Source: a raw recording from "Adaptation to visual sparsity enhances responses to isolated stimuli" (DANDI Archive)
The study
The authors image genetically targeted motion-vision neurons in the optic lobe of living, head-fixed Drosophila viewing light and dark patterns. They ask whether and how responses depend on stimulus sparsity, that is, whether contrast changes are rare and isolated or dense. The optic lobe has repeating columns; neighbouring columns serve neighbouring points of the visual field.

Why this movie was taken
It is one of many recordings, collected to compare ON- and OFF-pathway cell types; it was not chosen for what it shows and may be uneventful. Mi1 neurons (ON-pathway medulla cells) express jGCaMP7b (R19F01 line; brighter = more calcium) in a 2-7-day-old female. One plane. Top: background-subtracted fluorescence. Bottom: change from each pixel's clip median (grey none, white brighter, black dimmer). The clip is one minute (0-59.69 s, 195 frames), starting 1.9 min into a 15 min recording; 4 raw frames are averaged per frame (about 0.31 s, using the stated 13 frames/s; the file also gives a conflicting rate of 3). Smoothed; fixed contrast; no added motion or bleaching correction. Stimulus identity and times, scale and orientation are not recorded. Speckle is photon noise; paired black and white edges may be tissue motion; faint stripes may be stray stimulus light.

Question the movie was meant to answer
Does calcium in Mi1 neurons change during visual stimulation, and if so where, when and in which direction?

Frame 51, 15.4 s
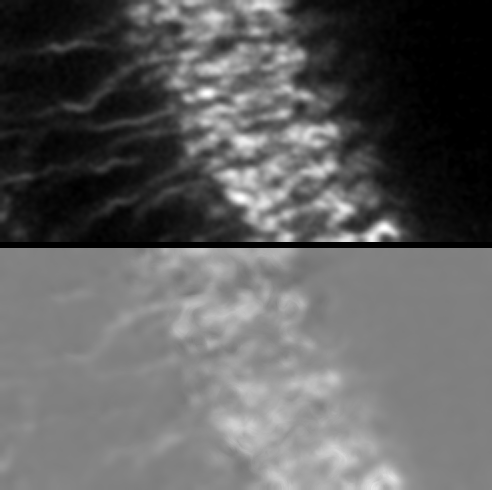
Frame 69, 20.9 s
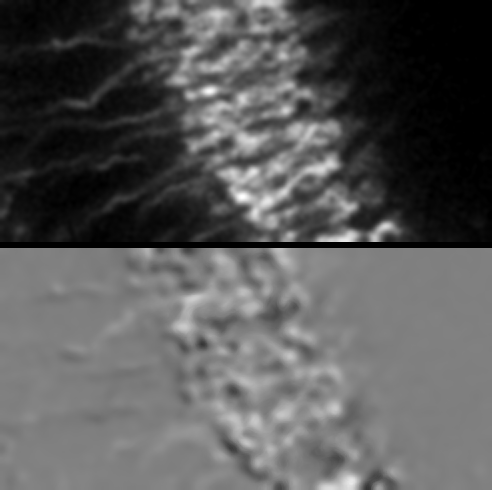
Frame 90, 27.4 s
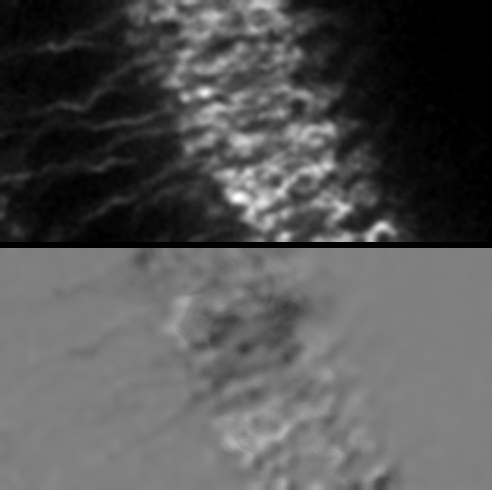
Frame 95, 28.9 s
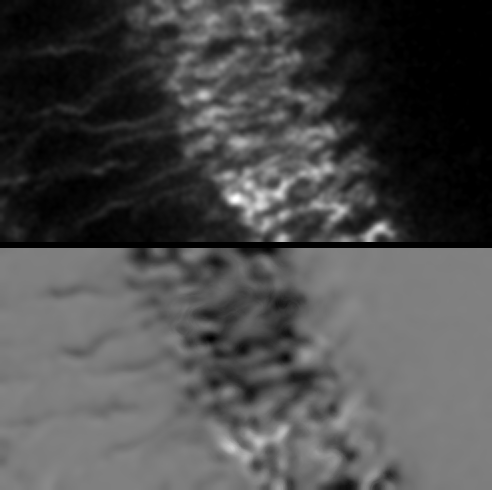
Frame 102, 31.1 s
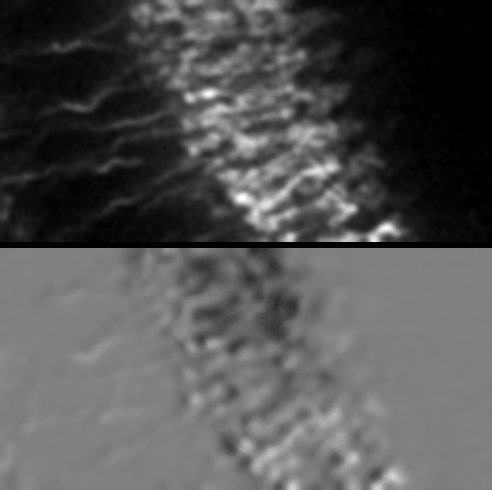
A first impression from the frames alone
One Mi1 column's two-patch footprint swings both up and down repeatedly. The notes count three activations (47.7-48.0, 56.6-57.2 and 58.8 s). On the contact sheets, two patches at what look like the same places are also bright at 15.1 s and are among the darkest spots at 37.2 and 42.5 s. The same arbors therefore seem to move above and below median, and the two depths move together each time. At 15.1 and 42.5 s displacement edges are weak, so these are not simply movement. Inference: this is a functional unit with calcium headroom in both directions, so Mi1 may hold tonic calcium that L1 glutamate lowers in the dark and that rises with light. If so, this column reports local contrast of both signs. Alternatives are an unusually bright structure entering and leaving focus, or two neighbouring cells that share input.

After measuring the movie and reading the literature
One column of fly Mi1 neurons lights together
In a fly's visual relay layer one narrow strip, probably one Mi1 column, brightened at two depths together three times in a minute, but it never clearly dimmed on its own, and this is ordinary for these cells.

What could not be tested comes first. There is no stimulus log, reference channel or access to the full 15 minutes, so stimulus drive, contrast sign, true focus and the L1 mechanism stay open. The proposed column-specific swing in both directions came out against the claim: 0 joint downward events beyond 2 SD, with 3 joint upward events beyond 2.5 SD.

Mi1 cells repeat once per column and carry arbors at several depths, so local light should brighten a strip across the layer. The first reader saw two patches and read them as one column. That half holds. Patches placed from 47.7-48.0 s still correlate at 0.70 in held-out frames after motion, neurites and layer mean are removed, and the map is one oblique strip. Local contrast at the two depths correlates at 0.72, and at 0.50 with all three events removed; circular shifts reach at most 0.21 and 0.27. The events are not lateral motion. Texture components from outside the strip do not predict them when fitted without them; fitted with them they absorb part, so focus is unlikely but not excluded for the last two, which follow a large movement.

The rest is narrower than claimed. At 15.1 s the whole layer is bright, and at 37.2 and 42.5 s a broad region and the neurites are dim. The strip is only -1.4 and -1.3 SD below its flanks; a template fit gives -2.9 SD at 42.5 s, so a small local part is possible. A slow fall through the minute makes 'below median' differ from 'below rest'. The gap between patches is largely display: its fractional change, 0.26, equals the shallow patch's 0.27. The depths sometimes part, as at 45.2 s.

This strip is not unique, nor is strong coupling universal: 5 of 13 positions exceed r 0.5, and 10 of 13 have their best partner within 6 px. Along-depth coupling appears in 4 of 4 other Mi1 movies, weakly in three; motion-only surrogates give none.

The nearest paper opened, PMC13211874, shows Mi1 calcium rising to a plateau in light and returning to baseline at offset. Mi1 is unicolumnar, is imaged at several depths and loses calcium when L1 is driven; ON selectivity also needs GABA. The dataset abstract already reports linear responses to dense stimuli; the paper was not found in open PMC. What is left is a clean example of expected columnar activity; one cell or two remains open.

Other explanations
1. Lateral motion. Against: surrogate at most 0.01, non-rigid correction keeps the events, same shift without an event at 49.2-49.8 s. Probability 0.03.

2. Focus change. For: events 2 and 3 follow the 50-55 s movement, q is 0.94 at 58.8 s, and texture plus motion fitted with the events included explains 23% of variance. Against: patch texture r 0.95-0.99; texture components fitted without the events do not predict them. True axial position is unmeasured. Probability 0.05 for the first event, 0.15 for the later two.

3. Two neighbouring cells sharing input. Not excluded; shallow and deep peaks are at slightly different positions. Probability 0.3, compatible with the best explanation.

4. Laser or stray-light change as the dips. Against: regional. For: neurites dip too, no reference channel. Probability 0.15.

5. A true column-specific downward response. Against: 0 joint events at 2 SD. For: template -2.9 SD at 42.5 s. The 15 s detrending would hide slow ones. Probability 0.12.

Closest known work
Nearest: PMC13211874 (opened). Mi1 calcium rises at light onset, decays to a sustained plateau and returns to baseline at offset; receptive fields have a fast ON and slow OFF part. Same: cell type, rise and fall. Differs: averaged axon-terminal ROIs, known stimulus. Left as new: only a per-column, two-depth view in one clip, which is expected.

PMC6845231 (opened): Mi1 calcium in M1, M5 and M9/10; ON responses need glutamatergic and GABAergic inhibition. Differs: full-field flashes, averages.

PMC6079023 (opened): driving L1 lowers Mi1 calcium in M8-10. Differs: ex vivo, optogenetic, inverse indicator.

PMC5435463 (opened): EM shows Mi1 is unicolumnar. Anatomy only.

PMC6823504 (opened): Mi1 voltage and glutamate filters from about 13 Hz imaging. Method.

PMC8371135 (opened): contrast opponency in T5 inputs. Other cells.

PMC7485980 (opened): L2 and serotonin. Not close.

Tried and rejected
- Raw patch correlation (r 0.90) rejected: the whole layer shares a trend and distant patches reach 0.6-0.9.
- My first wording that coupling is a property of every column is withdrawn: 5 of 13 positions exceed r 0.5. A fixed slope may not fit every column.
- Same-offset null gave no special status to this strip, because such pairs lie along the column axis.
- Processing: clip-median subtraction makes the up/down sign relative and shows brighter pixels as larger change. Four-frame averaging (0.31 s) and 2.2 px smoothing cannot link patches 40 px apart, and motion alone does not, but blur may fill the gap. Choosing one minute out of 15 limits the counts. Frames 170-177 are too displaced to use.
- First registration script failed on a library argument, redone in a check. Reverse correlation was impossible.

